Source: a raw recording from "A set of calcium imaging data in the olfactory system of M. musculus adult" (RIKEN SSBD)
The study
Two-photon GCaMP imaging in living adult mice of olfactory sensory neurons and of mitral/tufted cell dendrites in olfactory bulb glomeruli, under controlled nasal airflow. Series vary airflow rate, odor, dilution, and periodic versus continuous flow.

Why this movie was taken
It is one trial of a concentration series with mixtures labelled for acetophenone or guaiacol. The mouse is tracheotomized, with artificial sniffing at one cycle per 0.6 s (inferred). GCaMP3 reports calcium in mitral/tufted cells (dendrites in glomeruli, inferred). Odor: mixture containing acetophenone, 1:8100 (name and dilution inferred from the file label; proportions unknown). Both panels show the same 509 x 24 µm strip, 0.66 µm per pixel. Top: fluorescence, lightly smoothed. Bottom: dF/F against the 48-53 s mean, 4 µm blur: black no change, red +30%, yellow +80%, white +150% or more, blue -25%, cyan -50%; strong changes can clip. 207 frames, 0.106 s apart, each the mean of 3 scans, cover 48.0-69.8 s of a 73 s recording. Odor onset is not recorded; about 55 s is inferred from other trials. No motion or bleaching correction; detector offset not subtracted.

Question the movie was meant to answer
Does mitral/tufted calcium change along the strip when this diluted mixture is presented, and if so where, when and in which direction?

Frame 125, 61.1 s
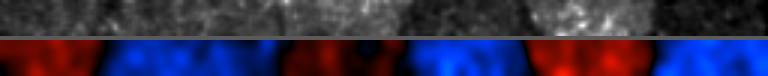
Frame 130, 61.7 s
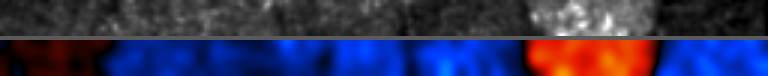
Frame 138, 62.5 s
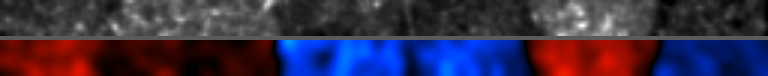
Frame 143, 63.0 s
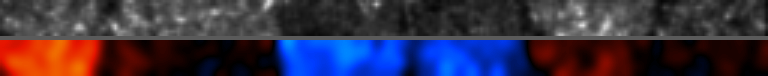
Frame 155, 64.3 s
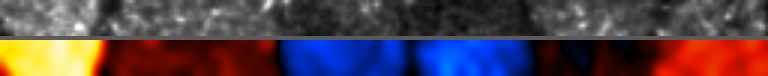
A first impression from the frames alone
Off-surge over two sniffs as the centre loses its odor pulse. Seen: this block pulsed to about +28% under odor. It then climbs from about +12% to +45% by 61.6 s, dips and repeats near +45% at 62.1 s before fading, while the centre falls to about 17% below baseline and then lower. Both of its neighbours stay suppressed. Inference: release from inhibition coming from the centre, or sensory neurons freed from a competing mixture component. Since the surge follows the sniff, it still needs airflow-timed input, which favours changed gain or receptor competition over pure intrinsic rebound.

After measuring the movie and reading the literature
One smell-map unit surges as odor fades
In one mouse, a single olfactory-bulb glomerulus answered an acetophenone-labelled odor mixture modestly and then grew to about one and a half to two times its response for two to four artificial sniffs as the odor ended (2 of 2 trials); it did not do so with a guaiacol-labelled mixture (1 trial), and the cause is untested.

Tests that would decide the cause, namely components presented singly, sensory-axon imaging, measured odor concentration and varied odor duration, cannot be run on these files. What follows is one glomerulus-like block in one mouse, three trials.

The strip crosses six blocks of mitral/tufted dendrites. Block 5 pulses once per artificial sniff during the acetophenone-labelled mixture. At odor offset two sniffs average 0.71 and 0.67, against 0.33-0.40 in the six before, then it fades. The tissue does not shift, the adjacent gap does not brighten and every quarter of the block rises. The first reader's display values are right. The surge is mainly a raised mean, not a larger sniff pulse, with phase advanced about 40 degrees. Scan averaging, smoothing and the fixed baseline cannot make such an event in one block only.

It repeats in the other acetophenone-label trial over four sniffs (0.58, 0.75, 0.82, 0.62 against 0.36-0.48), making 2 of 2. It is absent in the single guaiacol-label trial, where the block reaches 290% and simply declines.

The first reader's trigger, release from the centre, is poorly supported. The centre runs almost identically in both acetophenone-label trials in the sniff from 60.72 s, yet block 5 is raised in one and not in the other. In the guaiacol-label trial the centre collapses without a surge. Limits: the lead is one sniff in 1 of 2 trials, the frame-level z scores I first used proved uncalibrated, and the guaiacol-label trial differs in drive.

The reader's other idea, relief from a competing component, fits better and is inference. Block 5 is far more responsive to the guaiacol-labelled mixture, and that response clears slowly, so an exciting component could outlast a suppressing one. Several results do not favour this. The delayed, dipping onset occurs in 3 of 3 trials, including guaiacol, so it is not specific. The in-odor response is equal at both labelled dilutions. Published work found mixture suppression in only 5.7% of glomeruli and little evidence for lateral suppression of M/T cells. A non-monotonic concentration response remains live.

The source paper could not be opened; by inference it is Iwata et al. 2017, whose Figure 6/S6 may plot these trials. The nearest result opened is the OFF response of juxtaglomerular neurons. What is left is an already excited M/T glomerulus growing at the offset of a mixture. I rate it a new case of a known kind.

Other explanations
1. Release specifically from the centre block (about 8%). For: near coincidence in main (1 of 2). Against: the lead in 1:2700, and 1 of 1 guaiacol-label trial where the centre collapses without a surge; that trial has a different, stronger drive, so it is not a clean control.
2. Non-monotonic response: falling odor crosses a preferred concentration (about 20%). For: nearly half of M/T glomeruli peak then fall with concentration in PMC11908152. Against: equal in-odor response at two labelled dilutions; no surge under the strongest drive. Not excluded.
3. Slow arrival and clearance of one exciting component alone, without suppression (about 5%): explains late onset and tail, not an increase after offset.
4. Intrinsic rebound (about 5%): the block is above baseline during odor.
5. Airflow or valve transient at switch-off (about 6%): no matching jump in blocks 3, 4 or 6, none in the guaiacol-label trial. Valve times are not recorded.
6. Motion, focus, bleed or display (about 1%): rejected. The 3-scan averaging (0.106 s) and light smoothing cannot create a two- to four-sniff rise confined to one block in two recordings; averaging does blur sub-0.1 s order and peak height. The dF/F baseline is fixed and scales all later frames equally, so it cannot create a change at 61 s. The excerpt (48-69.8 s) contains the whole event. A single optical strip cannot show glomeruli outside it, which matters for rival inhibitory sources.

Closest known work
Nearest: PMC3578271 (passages opened), OFF calcium responses in mouse juxtaglomerular neurons, with latency following odor duration. Same: calcium rise at offset. Differs: interneurons and a single odor. Left as new: an already excited M/T glomerulus growing at the offset of a mixture, in 2 of 2 trials of one label.
PMC7335155 (passages opened): antagonism in sensory neurons, acetophenone in the odor panel; no offset unmasking in the passages read.
PMC11908152 (passages opened): non-monotonic M/T glomeruli; steady concentrations.
PMC8059884 (passages opened): multi-sniff glutamate and M/T dynamics; slow return after offset, and little evidence for lateral suppression, which counts against the bulb-inhibition version.
PMC3243692 (passages opened): binary mixtures; suppression in only 5.7% of glomeruli, which counts mildly against mixture suppression.
PMC5719977 (passages opened): background adaptation; nothing relevant returned.

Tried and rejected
Motion, focus and gap controls; duplicate and saturated frames: none explain it. Frame-level z scores were tested on in-odor frames and found uncalibrated, so dropped. Sniff phase at offset: baseline centre peaks fall at 54.89 s in both acetophenone-label trials, though fitted phases differ by 20-30 deg, much less than one sniff. Block 2 as a marker of general release: its clear recovery is at about 61.9 s, after the surge starts, with only a small earlier rise in main, so it does not identify a common release. All ten searches used; an eleventh was refused.

